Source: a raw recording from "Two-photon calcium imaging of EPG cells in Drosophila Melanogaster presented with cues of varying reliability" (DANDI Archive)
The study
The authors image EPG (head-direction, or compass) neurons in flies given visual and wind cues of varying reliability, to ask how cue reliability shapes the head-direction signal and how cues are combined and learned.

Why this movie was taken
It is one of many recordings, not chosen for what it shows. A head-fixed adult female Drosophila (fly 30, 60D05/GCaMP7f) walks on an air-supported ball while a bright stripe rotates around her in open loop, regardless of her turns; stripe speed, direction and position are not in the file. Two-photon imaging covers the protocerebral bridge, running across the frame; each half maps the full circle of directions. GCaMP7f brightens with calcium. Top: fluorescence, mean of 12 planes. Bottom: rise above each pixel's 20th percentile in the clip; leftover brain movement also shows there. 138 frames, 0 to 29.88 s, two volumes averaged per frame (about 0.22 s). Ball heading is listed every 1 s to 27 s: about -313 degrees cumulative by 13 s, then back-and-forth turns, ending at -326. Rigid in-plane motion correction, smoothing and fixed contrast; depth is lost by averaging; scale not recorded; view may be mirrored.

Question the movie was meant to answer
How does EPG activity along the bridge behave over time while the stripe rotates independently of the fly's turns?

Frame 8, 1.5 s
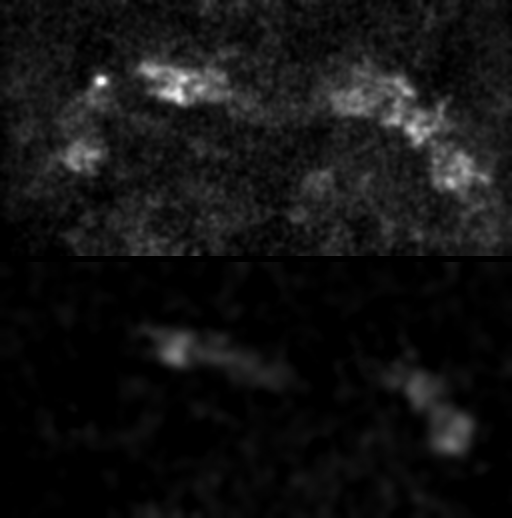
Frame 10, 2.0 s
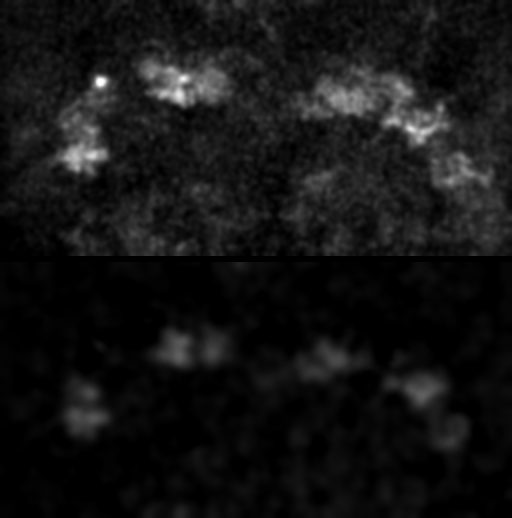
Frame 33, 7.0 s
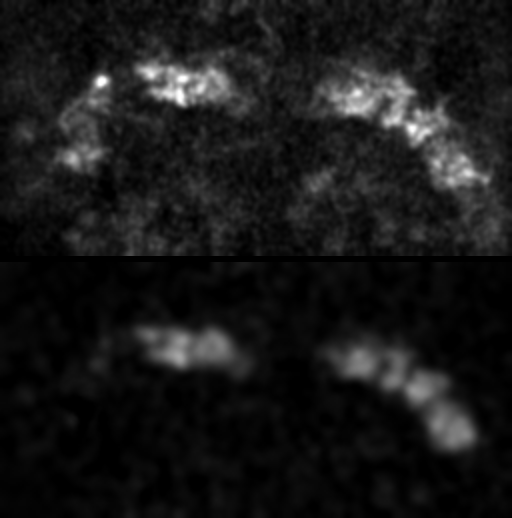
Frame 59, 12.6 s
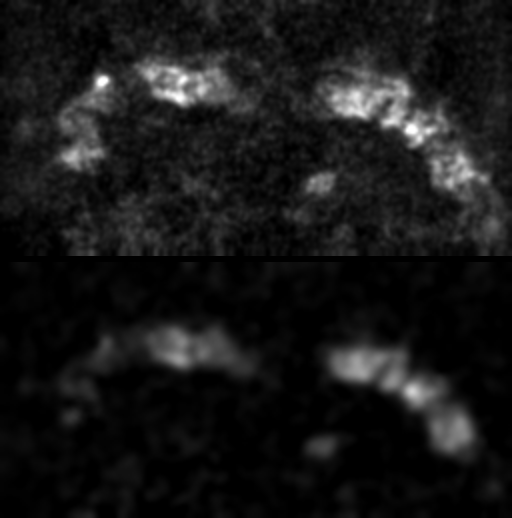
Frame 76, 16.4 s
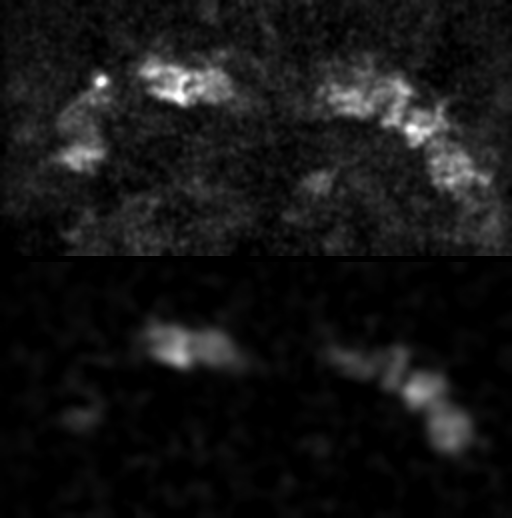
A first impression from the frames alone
The compass falters at one fixed stretch of the map, which could mark a sector where the stripe gives poor input. Seen in frames: except for the step back at 29.7 s, stalls and double peaks gather at the wrap (2.0, 15.3, 24.6, 26.4 s), while the outward sweep from the midline patch repeats well (for example 21.4-22.2 and 27.0-27.5 s). A network that is simply too slow for the stripe should lag all around the ring. Inference: if the bump is locked to the stripe, a fixed map position is also a fixed stripe azimuth, so the stall could occur where the stripe leaves the display or the eyes' useful field, or where ring-neuron coverage is sparse. The old peak would then persist until the stripe is seen again. Alternatives are weakly labelled glomeruli there or uneven EPG connections. Display coverage is not in the background.

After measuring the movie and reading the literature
Fly compass often hops at one point
In one recording of one fly, the compass signal followed a circling stripe fairly smoothly until about 14 seconds and then, in 7 of 8 later laps, stepped back or made a big hop at about the same point of the lap; the cause is untested, because the stripe's position is not recorded and the fly's own turns kept time with the stripe.

What cannot be tested comes first. The file does not give the stripe's position, and the bump of EPG activity, which marks heading, stayed locked to an inferred stripe rhythm throughout. A place on the map and a phase of the stripe's lap are therefore the same thing here. No movie of this fly at the same speed with another direction or offset was available.

Within that limit, part of the observation stands. The bump circled once every 1.9 s, about 189 deg/s. After a faltering first lap it swept round nearly evenly. From 14 s, 7 of 8 laps contain a backward or very large step around one phase of the lap, against 1 of 7 before, the start-up lap. The split was chosen after seeing the data. Offset consistency falls to 0.16-0.39 in one eighth of the lap and stays at 0.84-0.99 elsewhere under three map calibrations. A simulated, calcium-blurred steady bump does not do this.

Some measurements speak against a neat story. Failures do not cluster by decoded bump position. Strict double peaks appear in only 6 of 73 late frames. Each frame blurs about 41 degrees of stripe travel, so two lit places may be successive, and a backward step may be a forward hop. Lap quality follows neither turning nor time significantly.

The cause is open. Weak visual drive at one stripe position fits the fixed phase, but the source's display spans 360 degrees with one top-row panel missing, and most laps before 14 s passed the same point. The fly's own turning keeps time with the stripe, by about 60 deg/s, and changed from mostly one way to back-and-forth near 13 s, so self-motion could push the bump at the same phase; heading at 1 Hz is too coarse to tell. Midline glomeruli are dim, which keeps a labelling bias possible, although the suspect bins peak near full range in early laps.

None of three other open-loop movies shows the same failure point. The same fly at about 31 deg/s showed no stall sector, but it was decoded with its own map and differs in speed and direction. Another fly at similar speed alternated between two regions, and a third did not track clearly.

The nearest paper opened is the source, PMC12321575, which tested this speed series in an Extended Data figure I could not see. What may be new is only the late-onset, lap-locked failure, in one movie of one fly. Original stripe position and finely sampled heading would decide the cause.

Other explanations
1. Stripe-locked self-motion, about 30%. For: turning follows stripe phase (about 59 deg/s early, 65 late; R2 0.76 and 0.75; p 0.002 and 0.001), and mean turning went from -22.6 to -2.2 deg/s at about 13 s, near when failures begin. Against: lap quality does not correlate with mean or maximum turning (rho -0.44, p 0.12; -0.33, p 0.24; n = 14); no link in the slow movie (|r| <= 0.11). Heading at 1 Hz aliases this rhythm and fits best at 0.534 Hz against 0.524 for the bump, so their relative phase is uncertain.

2. Labelling or connection differences near the midline glomeruli, about 15%. For: raw signal range there is the lowest of the main bridge segments (about 30-65 raw units against 150-215 in the brightest; plot), and some of these positions lie in the suspect bins. Against: after scaling they peak at 0.91-0.98 before 14 s, and bin 1 also includes a bright left outer glomerulus.

3. A change of state or visual adaptation after 14 s, with the weakest point failing first, about 15%. Fits the onset; not measured, and lap quality does not correlate with time (rho -0.21, p 0.46).

4. Averaging and calcium decay as sole cause, under 5% (a check null), although they can create apparent double peaks.

5. General slowness alone: disfavoured, since seven of eight bins stay consistent.

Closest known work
Nearest opened: PMC12321575 (source). Same: EPG imaging in the bridge with an open-loop rotating stripe at a series of speeds; after cue shifts the bump sometimes follows and sometimes does not. Differs: no failure tied to one part of the lap in the passages read. Left as possibly new: only the lap-phase-locked failure with late onset, in one movie.

PMC5440168 (opened): cue jumps reset the E-PG bump and turns move it through P-EN; its model, not its imaging, shows sticking for small turns; 240 deg arena with rear gap skipped. PMC5328262 (opened): model of the 270 deg arena mapped on the whole ring; transitions between two stimuli, not a stall at one azimuth. PMC11349202 (opened): model using ring-neuron receptive fields over a 270 deg field; no stall in passages read. PMC5306390 (abstract only): spiking bridge model with persistence and locking. PMC4704792 could not be opened. Searches found nothing closer.

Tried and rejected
Three bridge-to-angle maps: same octant. Steady-bump simulation: no stalls. Clustering by decoded bump position: not significant. Strict two-peak count: few frames. Lap quality against turning or time: not significant. Fly 63 decoded on its own map: map degenerate (91 positions in one bin), discarded, as is its a check printout, which lacked mean subtraction. Naming the stripe speed: about 189 deg/s fits neither listed 180 nor 200 deg/s exactly. Not run: lap-level test, matched lap counts at other phases, correction for dependence between frames.

Could processing have made it? Each frame averages two volumes (0.22 s, about 41 deg of stripe travel) and calcium outlasts activity, so two peaks lit together may be successive positions. Steps near 120-150 deg have an ambiguous sign: a 'backward' step may be a forward hop. Depth averaging and dim midline glomeruli can bias decoded angle at fixed places. The simulated steady bump with the same frame averaging did not produce the failures; it did not simulate depth mixing. The clip covers the whole 276-volume file, so excerpting did not select the pattern.

